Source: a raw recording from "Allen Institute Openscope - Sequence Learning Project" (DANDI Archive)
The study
Head-fixed mice on a running wheel passively watch three 2 s greyscale natural movie clips (A, B, C) while two-photon microscopy images four visual cortical areas at two depths each. It asks whether cortical neurons come to predict a learned sequence, and whether this is common to several areas.

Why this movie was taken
One of many recordings, not chosen for what it shows. It is a random-order session with no earlier A-B-C training on record. Mouse 680787 (male, 96 days, Cux2-CreERT2;Camk2a-tTA;Ai93 GCaMP6f) is awake; anteromedial visual cortex (AM), 263 µm deep, 25 min into the session. GCaMP6f in upper-layer excitatory neurons brightens when a cell fires. Left: fluorescence. Right: dF/F against each pixel's median in this clip, 0% (black) to +59% (white), with extra smoothing. It lasts 59.26 s, 142 frames, about 0.42 s apart, each averaging 4 raw frames, so fast changes are blurred. Pixels 1.21 µm; each panel is about 390 µm wide. Motion-corrected by the authors; flickering speckle is noise. Stimuli change every 2 s from 0.8 s; grey screens start at 8.8, 42.9, 48.9, 52.9, 54.9 and 58.9 s. The mouse runs throughout (27 to 41 cm/s, 3 s means).

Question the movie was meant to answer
Before sequence training, which AM cells change in brightness, when, and is there any relation to the clips, grey screen or running?

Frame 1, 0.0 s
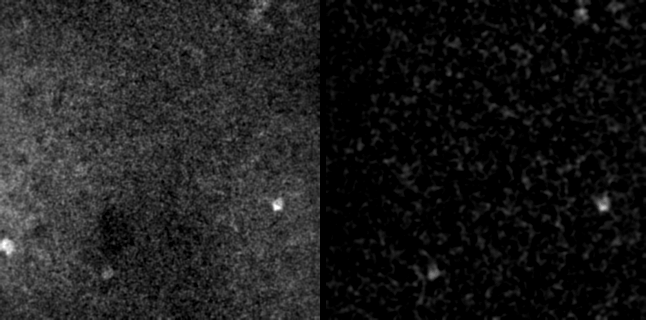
Layer 2/3 excitatory neurons of area AM, a higher visual area, are embedded here in a felt of dendrites and axons. AM receives input from primary visual cortex and, in other work, also carries signals tied to running and arousal. When a neuron fires, calcium enters through voltage-gated channels and binds GCaMP6f, which brightens within tens to hundreds of milliseconds and fades over roughly a second, so each flash reports recent spiking, probably a burst. Without earlier sequence training, any clip response should reflect visual tuning rather than learned order, and since the mouse runs throughout, there is no rest period for comparison.

Activity is sparse at this moment, with a clip presumably still on screen before the 0.8 s change. One soma-sized cell, about 13 µm across, is bright and well above its own median, so it has probably just fired. A dimmer cell beyond the dark patch and one or two near the field's edge are also raised. Another bright cell, at the opposite edge from the first, shows no dF/F rise, so it is near its usual level: steady activity, high indicator expression or filled, unhealthy cytoplasm could explain it. Most other neurons are indistinguishable from the diffuse neuropil, and the dark patch is probably a vessel's shadow.

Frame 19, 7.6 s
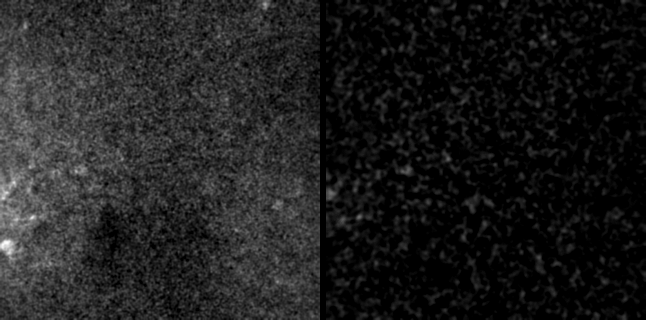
Layer 2/3 neurons in AM fire here as discrete bursts, with a small and changing set of cells active rather than the whole population. During clip B, which began at 0.8 s, two dim cells rise by 1.3 s. Three more then start within one 0.4 s step, by 1.7 s: a cell near the field's edge that becomes very bright, another that is strongly raised by 2.1 s, and the cell beyond the dark patch, flashing a second time. Onsets this close together, about 0.9 s into the clip, could reflect shared visual input, but a single presentation cannot separate this from a common arousal signal or chance. The strongest is still fading at 3.8 s, and little stands out at 5.0 s.

A previously silent cell flares by 5.5 s, about 0.7 s into clip C, holds its calcium near peak from 5.9 to 6.7 s, is still strong at 7.1 s after the 6.8 s switch, and is almost back to baseline at 7.6 s. A plateau followed by a quick fall suggests spiking that continued for about a second and then stopped.

The cell bright at 0 s peaks at 0.4 s and rises again at 2.1 s as it fades, so it probably fired repeatedly at a falling rate. At 7.6 s, fine processes, probably dendrites or axons, brighten near the steadily bright cell; a slight focal shift could also reveal them.

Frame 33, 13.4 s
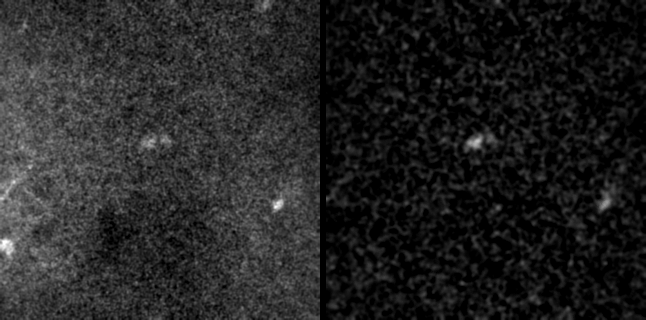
Most layer 2/3 AM neurons stay quiet as the clip gives way to grey at 8.8 s: no somatic burst stands out at 8.4 or 9.7 s, so this transition evokes no obvious population response. The cell that was probably the bright one at 0 s then flares by 10.5 s, before clip B at 10.8 s. Its spiking therefore did not need a clip on screen; delayed offset responses, running-related input or spontaneous firing could drive it. It dims at 11.3 s but is stronger again at 12.2 to 12.6 s, and calcium clearance alone cannot do that, so it fired again.

Two adjacent somata near the field's centre, about 20 µm apart, are bright by 13.4 s, about 0.6 s after clip B returns at 12.8 s. They do not start together. One is already faintly raised at 12.2 to 12.6 s, so it probably began before the switch, whereas its partner, the central neuron, shows nothing until 13.4 s. Clip input could recruit the central neuron and boost the other, but the early rise argues against one shared trigger.

Near the steadily bright cell, a fine process reappears with little dF/F, which favours a focal shift over neurite calcium.

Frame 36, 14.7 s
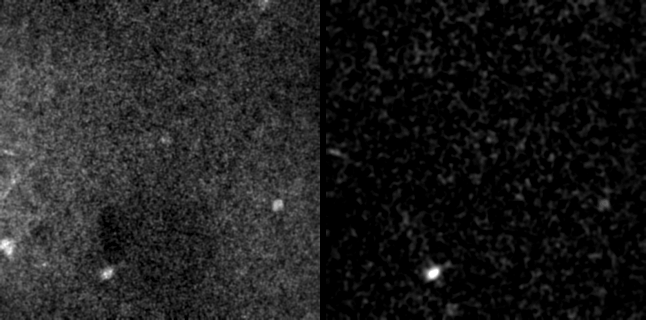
One layer 2/3 neuron beside the dark patch, probably the cell that flashed near 0 and 2 s, starts a strong burst. It is near baseline at 13.4 s, strongly raised by 13.9 s and very bright at 14.3 and 14.7 s. A climb followed by a plateau suggests repeated spiking that keeps pace with calcium clearance. Its onset, roughly 0.6 to 1.1 s into the clip B that began at 12.8 s, fits a feature within the clip better than a response to the switch, but spontaneous firing remains possible.

The repeatedly active cell across the field brightens again at 13.9 s, then declines by 14.7 s, as expected once firing slows. The adjacent pair separates. The cell that led at 13.4 s nearly vanishes at 13.9 s and faintly returns at 14.3 s, while its partner, the central neuron, nearly doubles its dF/F to a peak at 13.9 s and then decays through 14.7 s. Two somata 20 µm apart moving in opposite directions within one step are hard to explain by focus or shared neuropil, so they probably fire independently. The fine process also dims and returns, so running-related focal shift may still distort smaller changes. The neurons peak at staggered times, without a population-wide surge.

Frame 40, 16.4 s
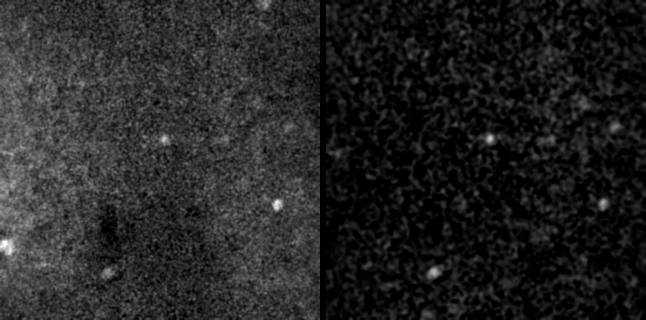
The neuron beside the dark patch keeps firing across the 14.8 s clip switch, so its burst is not confined to one clip presentation, although both presentations are clip B. It stays very bright through 16.0 s, then drops sharply by 16.4 s. Calcium clearance after one brief burst would probably have dimmed it sooner, so spiking likely continued for about 2 s. This fits slower input, including running-related drive or spontaneous activity, at least as well as a single clip feature.

Two other neurons rise about 0.8 s into the new clip. The central neuron, whose calcium had decayed to a low but still raised level at 14.7 to 15.1 s, climbs again at 15.6 s and is brighter at 16.0 s, while the repeatedly active cell across the field fires again. For the central neuron this is a second rise in the first second of two successive showings of clip B, which makes clip drive plausible, but two repeats can be chance. At 16.4 s, another cell and the surrounding neuropil rise faintly as the fine process fades, so a focal shift may contribute, including to the first neuron's sharp fall.

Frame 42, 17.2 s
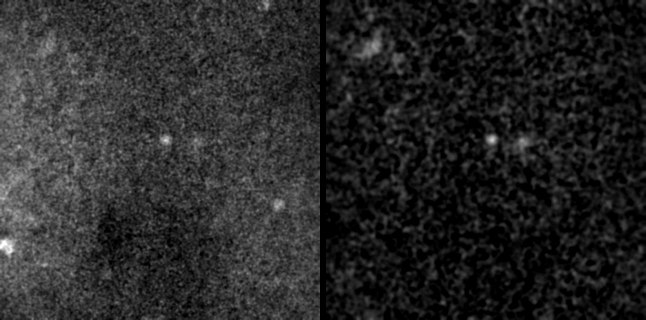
The central neuron keeps its calcium high across the 16.8 s switch to another showing of clip B, while the neuron beside the dark patch falls silent. The central cell is about as strong at 16.8 s and stronger at 17.2 s, so it probably kept spiking or fired again. The cell beside the dark patch fades through 16.8 s to near baseline by 17.2 s, as expected from calcium clearance after its burst. The repeatedly active cell across the field also loses most of its dF/F rise but stays visible, so its resting signal is fairly high.

Diffuse fluorescence rises across the whole field from 16.4 s to a peak at 16.8 to 17.2 s, by about a twentieth of the recorded signal and much less in the vessel's shadow. Because it starts before the switch, the new clip did not trigger it; a wave of neuropil activity, a change in arousal or a shift in depth could all do this.

A neighbour about 35 to 40 µm from the central cell brightens at 17.2 s, and a broad patch near the far edge appears, wider than one soma, so neuropil or out-of-focus cells probably contribute. Both stand on the raised background, which leaves them weak evidence for input from the clip.

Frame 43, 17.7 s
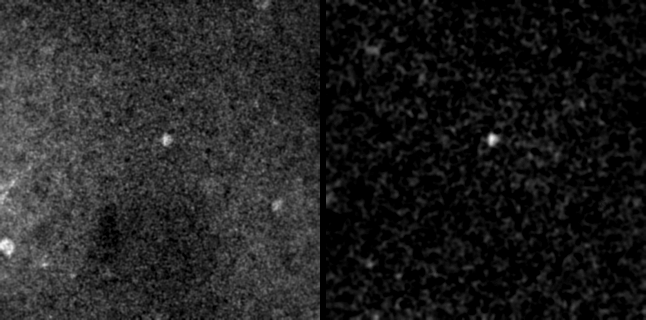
The central neuron is still carrying high calcium about 0.9 s into the clip B that began at 16.8 s. Its dF/F is stronger and fills more of the soma than at 17.2 s. Clearance alone would dim it, so it probably fired again, the third rise in three successive showings of clip B, although sharper focus could add to the gain.

Its neighbour about 40 µm away loses its signal within one 0.4 s step, the broad patch near the far edge shrinks to a faint remnant, and the diffuse brightening of the field drops back toward its usual level. Weak GCaMP6f signals could decay into noise this quickly. However, the fine process near the steadily bright cell reappears at the same moment, and that cell's outline sharpens. This strengthens the case that a brief focal shift, probably from running, or a short neuropil wave contributed to the 17.2 s signals, so they are weak evidence for input from the new clip. The repeatedly active cell stays near its resting level, leaving one clearly active neuron.

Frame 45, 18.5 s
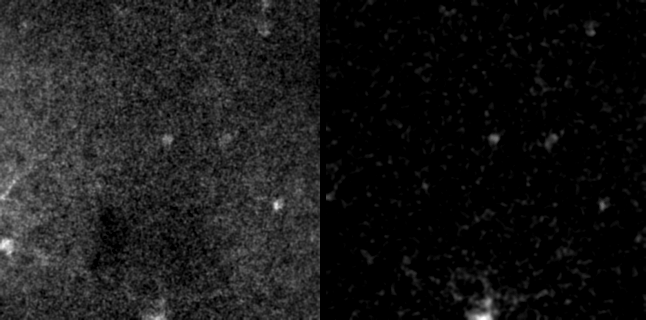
Firing in AM spreads from one neuron to several within a single clip, about 1.3 s after the 16.8 s switch to clip B. At 18.1 s the cell near the field's edge that flared near 2 s flares again, a cell about 70 µm from the central neuron rises faintly, and the repeatedly active cell fires again. The late onset argues against a response to the switch itself. The edge cell's earlier burst also began about a second into clip B, so clip content could drive it, but a brief rise in arousal or chance would fit two events as well.

The edge cell falls most of the way by 18.5 s, as a short burst might, while the fainter cell persists, supporting real calcium. The central neuron dims across both steps, as expected while its spiking slackens. Because the whole field darkens at 18.5 s, part of these falls may be optical.

A soma cut by another edge is faintly raised at 18.1 s and very bright at 18.5 s, with a ragged halo that could be dendrites or neuropil. The field stays aligned to well under a micrometre, so sideways motion did not bring it into view; a burst before the 18.8 s switch is likely, with a depth change as the remaining alternative.

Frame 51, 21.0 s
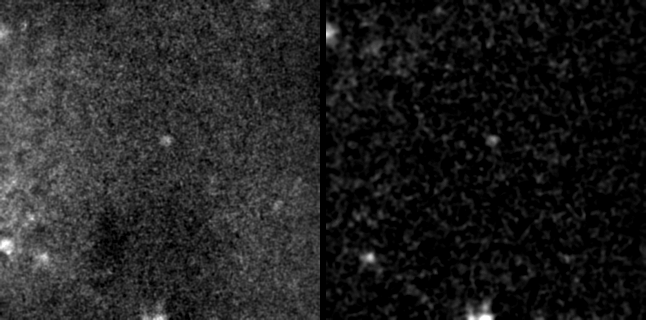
The central neuron fires again: calcium falls to a low level by 18.9 to 19.3 s, jumps by 19.8 s, holds through 20.6 s and drops at 21.0 s. This is its fourth rise in four successive showings of clip B (from 12.8, 14.8, 16.8 and 18.8 s), each within about the first second. Visual drive by this clip is now more plausible, but a cell bursting at its own roughly 2 s rhythm would look the same while one clip repeats.

Its companion about 70 µm away peaks at 18.9 s and is weak by 19.8 s, consistent with a short burst. The soma cut by the edge stays very bright for 2.5 s across two switches, so sustained spiking is likelier than a brief motion artefact.

Another edge cell starts at 19.8 s and flares at 20.2 s with a fine process below it, perhaps a dendrite, then decays as calcium clears. At 21.0 s a neuron about 45 µm from the steadily bright cell lights up, just after the 20.8 s switch. Meanwhile the repeatedly active cell sinks and the older fine process vanishes, so a focal shift may add to some of these changes.

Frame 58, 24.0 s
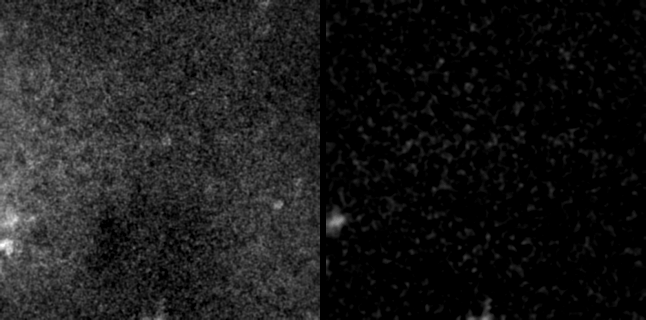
Activity shrinks to one or two neurons by 24.0 s as earlier bursts end. The central neuron climbs again from 21.4 s, peaks at 21.9 s, about 1.1 s into the clip B begun at 20.8 s, then decays to near baseline by 24.0 s. It has now risen in five successive showings of clip B, yet it only decays when clip A replaces B at 22.8 s. That contrast favours drive by clip B over a response to any clip onset, though a single change of clip could coincide with a self-generated pause.

The edge cell that flared at 20.2 s fires again at 22.3 s, doubling its dF/F partway through its decline, and is nearly silent by 24.0 s. The soma cut by the other edge fades over roughly 2.5 s, slow enough to suggest tapering spiking. The neuron that lit up at 21.0 s fades by 21.4 to 21.9 s, just as a cell about 35 µm from the steadily bright cell, and a small spot beside it, appear. That swap may be partly focal, since the fine process nearby is mostly absent while this cell shows. The repeatedly active cell rises briefly at 22.3 s and returns near its resting level.

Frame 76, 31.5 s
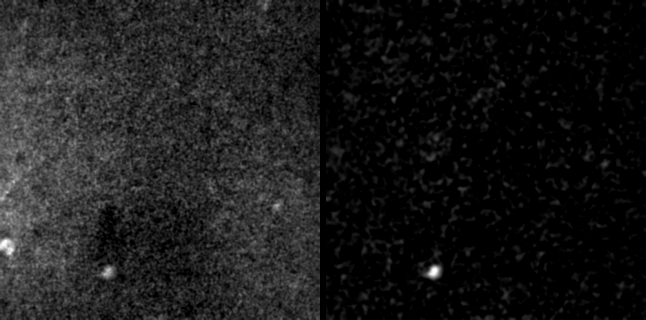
Firing in AM stays sparse, but neurons that burst earlier recur. The central neuron, quiet through clip A, jumps at 25.6 s, about 0.8 s after clip B returns at 24.8 s, and decays through 27.3 s. It adds at most a faint bump to the next clip B, at 27.7 s, and nothing to the one at 28.8 s. Its return with clip B strengthens the case for clip drive, and the fading response could be adaptation or a change of internal state.

The soma cut by the edge, nearly faded at 24.0 s, rises again by 24.4 s, just before the switch, is saturated from 24.8 to 26.1 s, then declines until gone by 30.3 s, with slow clearance or tapering spiking. The neuron beside the dark patch fires at 26.5 s, is nearly silent at 27.7 s, then bursts more strongly from 29.8 s and stays bright at 31.5 s, across the 30.8 s switch to clip A. Both bursts begin 1 to 1.7 s into clip B, so a repeated visual feature is possible, but so is intrinsic bursting.

The cell near the steadily bright one disappears when the fine process shows (26.5, 31.5 s) and is raised when it does not (27.3 to 30.3 s). That alternation suggests that focal shifts help reveal it.

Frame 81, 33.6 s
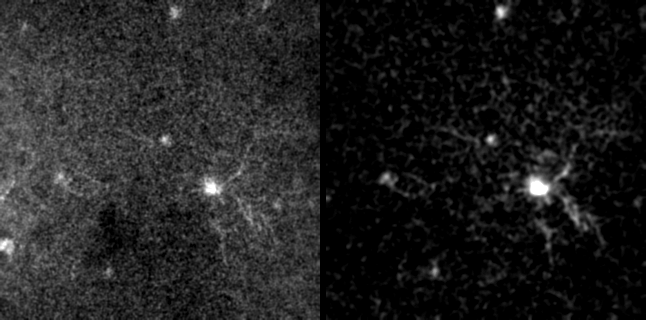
Several AM neurons become active around the 32.8 s switch from clip A to clip B, the broadest recruitment so far, though still a small minority. Their onsets are staggered. A small soma beside the central neuron rises by 32.4 s, before the switch, peaks at 32.8 s and fades through 33.6 s; it is probably the cell that led the adjacent pair near 13 s. A cell at the field's edge follows at 32.8 s and peaks at 33.2 s, and two more appear faintly at 33.2 s. The central neuron, about 20 µm from the first soma and silent until 33.2 s, jumps at 33.6 s, about 0.7 s into clip B, as it did in earlier showings.

One of the two faint cells, about 80 µm from the central neuron, saturates by 33.6 s, along with branches reaching 70 to 100 µm. These are probably its dendrites, where spikes travelling back from the soma open voltage-gated calcium channels, as in other layer 2/3 pyramidal cells [PMC8979587].

The new clip or an arousal change could recruit the later cells, but not start the first. Fine processes also appear elsewhere, so a focal shift may help reveal some of them. Meanwhile, the neuron beside the dark patch stays bright to 32.8 s, then fades as spiking subsides and calcium clears.

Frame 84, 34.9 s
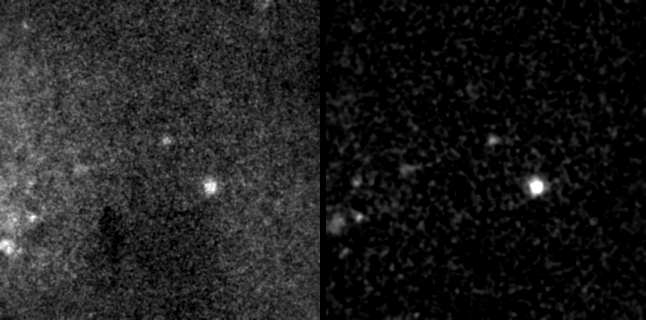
The strongly bursting neuron is coming down from its peak as the wider recruitment around the 32.8 s switch collapses. Its soma stays saturated through 34.5 s and shrinks modestly by 34.9 s, while its probable dendrites weaken from 34.0 s and are gone by 34.9 s. Thin dendrites, with more membrane per volume, usually clear calcium faster than the soma, so this order fits a burst that is tapering. However, the soma's outline also turns rounder, so a focal shift may have moved the branches out of view.

The other cells end separately. The edge cell nearly vanishes by 34.0 s, and another brightens to a peak at 34.0 s and is largely lost by 34.5 s. The central neuron holds its calcium to 34.5 s and is fading at 34.9 s, so it probably kept spiking for about a second within clip B. Right after the 34.8 s switch to clip C, a spot and a diffuse patch appear near the steadily bright cell as the fine process is absent. This matches the earlier focal alternation there, so it is weak evidence for a response to the new clip.

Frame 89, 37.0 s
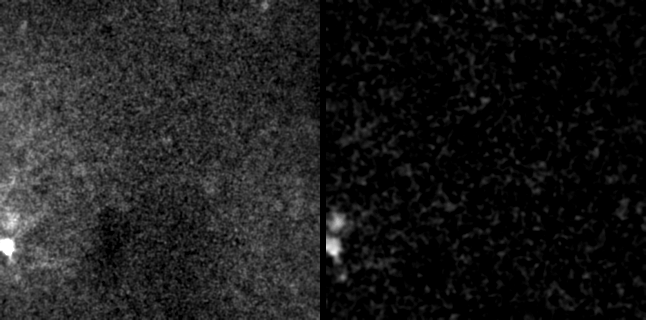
Calcium activity in AM shifts from the neuron that burst strongly at 33.6 s to two neighbours at the field's edge. The strong burster falls steadily from 34.9 s and is nearly gone by 37.0 s, a smooth decline over about 2 s that fits calcium clearance after spiking stops or tapers. The central neuron is nearly lost by 35.7 s; it does not rise in the clip C that began at 34.8 s.

The cell about 35 µm from the steadily bright one strengthens through 36.1 s and stays raised at 36.6 and 37.0 s. Sustained firing would do this, but the fine process that marks the other focal position stays weak or absent throughout, so a lasting shift in depth could also hold this cell in view.

Other processes appear beside the steadily bright cell at 36.6 and 37.0 s. They run out from its soma and brighten as it does, so they are probably its own dendrites. This cell, modestly raised from 36.1 s, jumps well above its median by 37.0 s, so it is probably a live, spiking neuron rather than merely dye-filled. The jump straddles the 36.8 s switch to clip A, but the earlier faint rise argues against the new clip alone; a focal shift could add to it.

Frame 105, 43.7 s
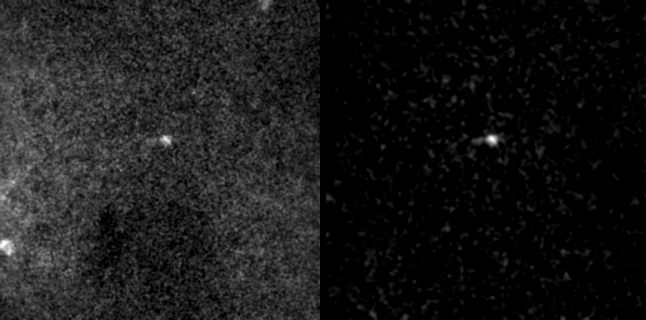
AM neurons keep taking turns, ending with the central neuron active shortly after the grey screen begins at 42.9 s. It shows no rise at 42.4 or 42.9 s, is raised by 43.3 s and peaks at 43.7 s, with a short process beside it that is probably a proximal dendrite filled with calcium during the burst. This is the cell that rose in many showings of clip B, so it can also fire with no clip on screen. A response to the end of clip A is possible, but no burst marked the grey transition at 8.8 s. A small cell near the steadily bright one flashes just before it, at 42.9 s.

The steadily bright cell drops near its median at 37.4 to 38.2 s, then surges in one step at 38.7 s together with a cell at another edge, before clip C begins at 38.9 s. Both dip at 39.1 s and recover, the bright cell by 39.5 s and the edge cell by 39.9 s, and the bright cell stays near saturation to 40.8 s before decaying until 43.3 s. Onset before the switch argues against the new clip as the trigger. Shared input could raise both, and a brief focal shift could explain the joint dip. The plateau and slow decline strengthen the case for a live, spiking neuron. A third neuron is raised from 41.6 to 42.0 s and fading by 42.4 s.

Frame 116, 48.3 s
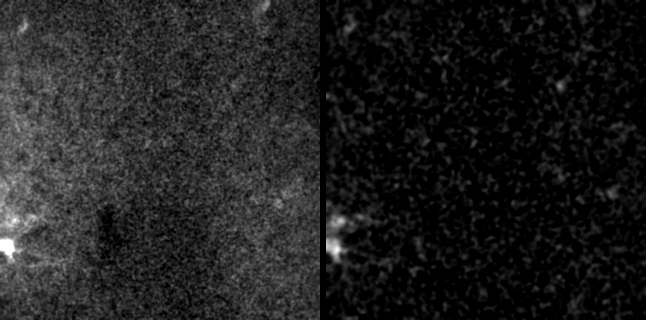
The steadily bright neuron bursts again late in the interval, together with its neighbour about 35 µm away, after AM had fallen almost silent. The central neuron dims from 43.7 s through 45.4 s and is nearly gone by 46.2 s, as expected from calcium clearance after spiking stops. The return of clip B near 44.9 s brings no new rise in this cell, so whatever made it fire in many earlier showings no longer does. No broad response appears either: the repeatedly active cell rises modestly by 46.2 to 46.7 s and fades by 47.5 s, and single-moment spots elsewhere are too brief to interpret.

The neighbour leads, raised by 47.9 s while the steadily bright neuron is still near its median. By 48.3 s the bright neuron has jumped and processes, probably its dendrites, show around it, so back-propagating spikes may be bringing calcium into them. Both onsets precede the grey at 48.9 s, so the grey screen did not trigger them. The same two cells were raised together near 37 s, which hints at shared input, although signal spilling from surrounding neuropil or a focal shift could add to their apparent coupling.

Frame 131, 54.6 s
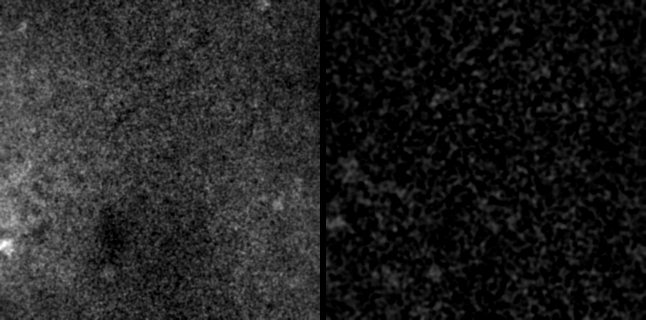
The steadily bright neuron reaches its strongest burst at 48.8 s, when its soma saturates and a crown of branches out to about 70 µm lights up around it. These are probably its dendrites, loaded with calcium by back-propagating spikes. The branches weaken at 49.2 s and are mostly gone by 49.6 s while the soma stays saturated, the order expected if thin dendrites clear calcium faster. The burst was under way before the grey screen of 48.9 s and continues into it, so it does not need a clip on screen. The neighbour about 35 µm away peaks later, at 50.0 s; both are weaker by 50.4 s and near baseline by 51.3 s.

One cell is raised at 50.9 s, about as clip C returns, and another near the field's edge flares at 51.3 s; both are almost gone by 52.5 s. The second could follow clip input, but the first is too early for a confident link.

During the next grey, from 52.9 s, the neighbour rises at 53.0 s, peaks at 53.4 s and fades by 54.6 s, while the steadily bright neuron stays near its median. Spillover from that neuron therefore cannot explain the neighbour's signal, and their coupling looks loose, though the neighbour's blurred outline leaves neuropil or focus as contributors.

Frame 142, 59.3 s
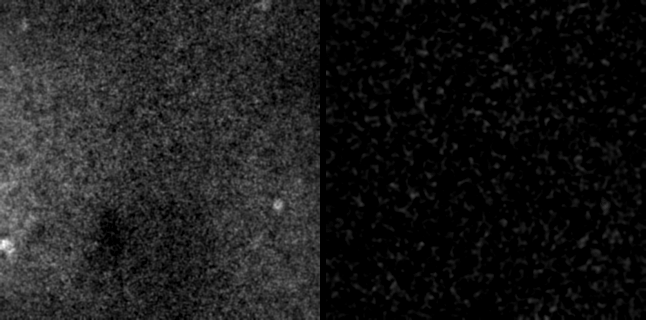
The neuron beside the dark patch bursts again, this time with no clip on screen. Grey has been continuous since 52.9 s, because the stimulus at 54.9 s is a second grey screen. The cell is faintly raised at 54.6 s, strong at 55.1 s, saturated from 55.5 to 56.3 s, then falls steeply by 57.2 s and is gone by 58.4 s, as expected when spiking stops and calcium is cleared. Firing this strongly about 2 s after the last clip ended weakens the idea that it needs a feature of clip B and favours intrinsic or running-related drive.

The repeatedly active cell is also raised at 55.5 s, near its resting level by 56.3 s, and raised again at 58.0 to 58.4 s, about 1.1 to 1.5 s into clip B. It therefore fires in both conditions. The central neuron stays silent through this showing of clip B. The steadily bright neuron's neighbour rises only around 57.6 s, too briefly to separate from a focal shift.

By 59.3 s, just into grey, no soma stands out. Over the minute, a few AM neurons burst recurrently. Most show no consistent link to clips or grey; the central neuron's rises cluster in the first second of clip B but are missing in several showings. Continuous running leaves its role untested.

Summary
In area AM, excitatory layer 2/3 neurons fire in bursts; calcium entry with each burst brightens GCaMP6f, which fades as spiking stops and calcium is cleared. Over this minute a small, changing minority was active, with no synchronous surge of somata; diffuse fluorescence rose by about a twentieth near 16.8 s. In this mouse line many spikes escape detection by calcium imaging [PMC8060029], so quiet cells need not be silent. The neuron beside the dark patch, raised at 0 s, burst at 1.7–2.5, 13.9–16.4, 26.5, 29.8–33.2 and 55.1–57.2 s. The central neuron rose in seven showings of clip B between 13.4 and 33.6 s and once after grey began, at 43.3 s. A soma cut by the edge was bright from 18.5 to about 23 s and again from 24.4 to about 29 s. The broadest recruitment came around the 32.8 s switch, when one neuron saturated along with probable dendrites at 33.6 s. The steadily bright neuron rose above its median at 37.0, 38.7–42 and 48.3–50.4 s, peaking with its own probable dendrites at 48.8 s, so it is probably alive and spiking. Many signals lasted longer than one brief burst should, which suggests sustained or repeated spiking.

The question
Partly answered. The movie shows which cells change and when: the neuron beside the dark patch, the central and repeatedly active cells, the edge somata, and the steadily bright cell with its neighbour. Most show no consistent link to clips or grey. Bursts crossed switches (14.8, 30.8 s), began before grey and continued into it (48.9 s), or arose within continuous grey (54.6 s), and neither clip nor grey onsets evoked a repeated population response.

The exception is the central neuron. It rose about 0.4 to 1 s into 7 of 13 showings of clip B, none of 11 showings of clips A or C, and one of five grey screens. It missed clip B at 0.8, 10.8, 26.8 (at most a faint bump), 28.8, 44.9 and 56.9 s. This suggests an unreliable preference for clip B in an untrained mouse, but the cell was singled out after the fact from about 19 sites, the showings cluster in time, and the chance level is about 2% before allowing for that. Burst onsets overall also favoured clip B (27 of 43, in 46% of the time), a weak hint that may reflect a slow change in activity. Running cannot be tested because the mouse never stopped; in other work, AM activity is on average lower with faster running during visual stimulation [PMC8967903].

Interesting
First, the central neuron seems to follow clip B, and only for a while. Visual drive gated by internal state or adaptation could explain this, as could self-paced bursting that happened to overlap a run of clip B. Confidence is moderate to low. Averaging all showings of each clip over the full session, with pupil and running traces, would decide it.

Second, in two neurons, processes reaching 70 to 100 µm brightened with a saturated soma (33.6 and 48.8 s) and faded before it. They are probably dendrites invaded by back-propagating spikes, which open calcium channels there in layer 2/3 cells [PMC8979587]. The same order in two cells raises confidence, although a focal shift could still contribute. Volumetric imaging with a calcium-insensitive red label would separate the two.

Third, the blurred neighbour of the steadily bright neuron appears almost only when a nearby fine process is out of view: in 30 of the 32 frames in which it is raised. Running can move the brain by several micrometres in depth [PMC7318612], so part of this cell's signal, and of its apparent coupling with the bright neuron, may be focal. It also rose alone at 53.0–54.2 s. Confidence in shared input is low. Depth-corrected, neuropil-corrected traces across the session would test it.

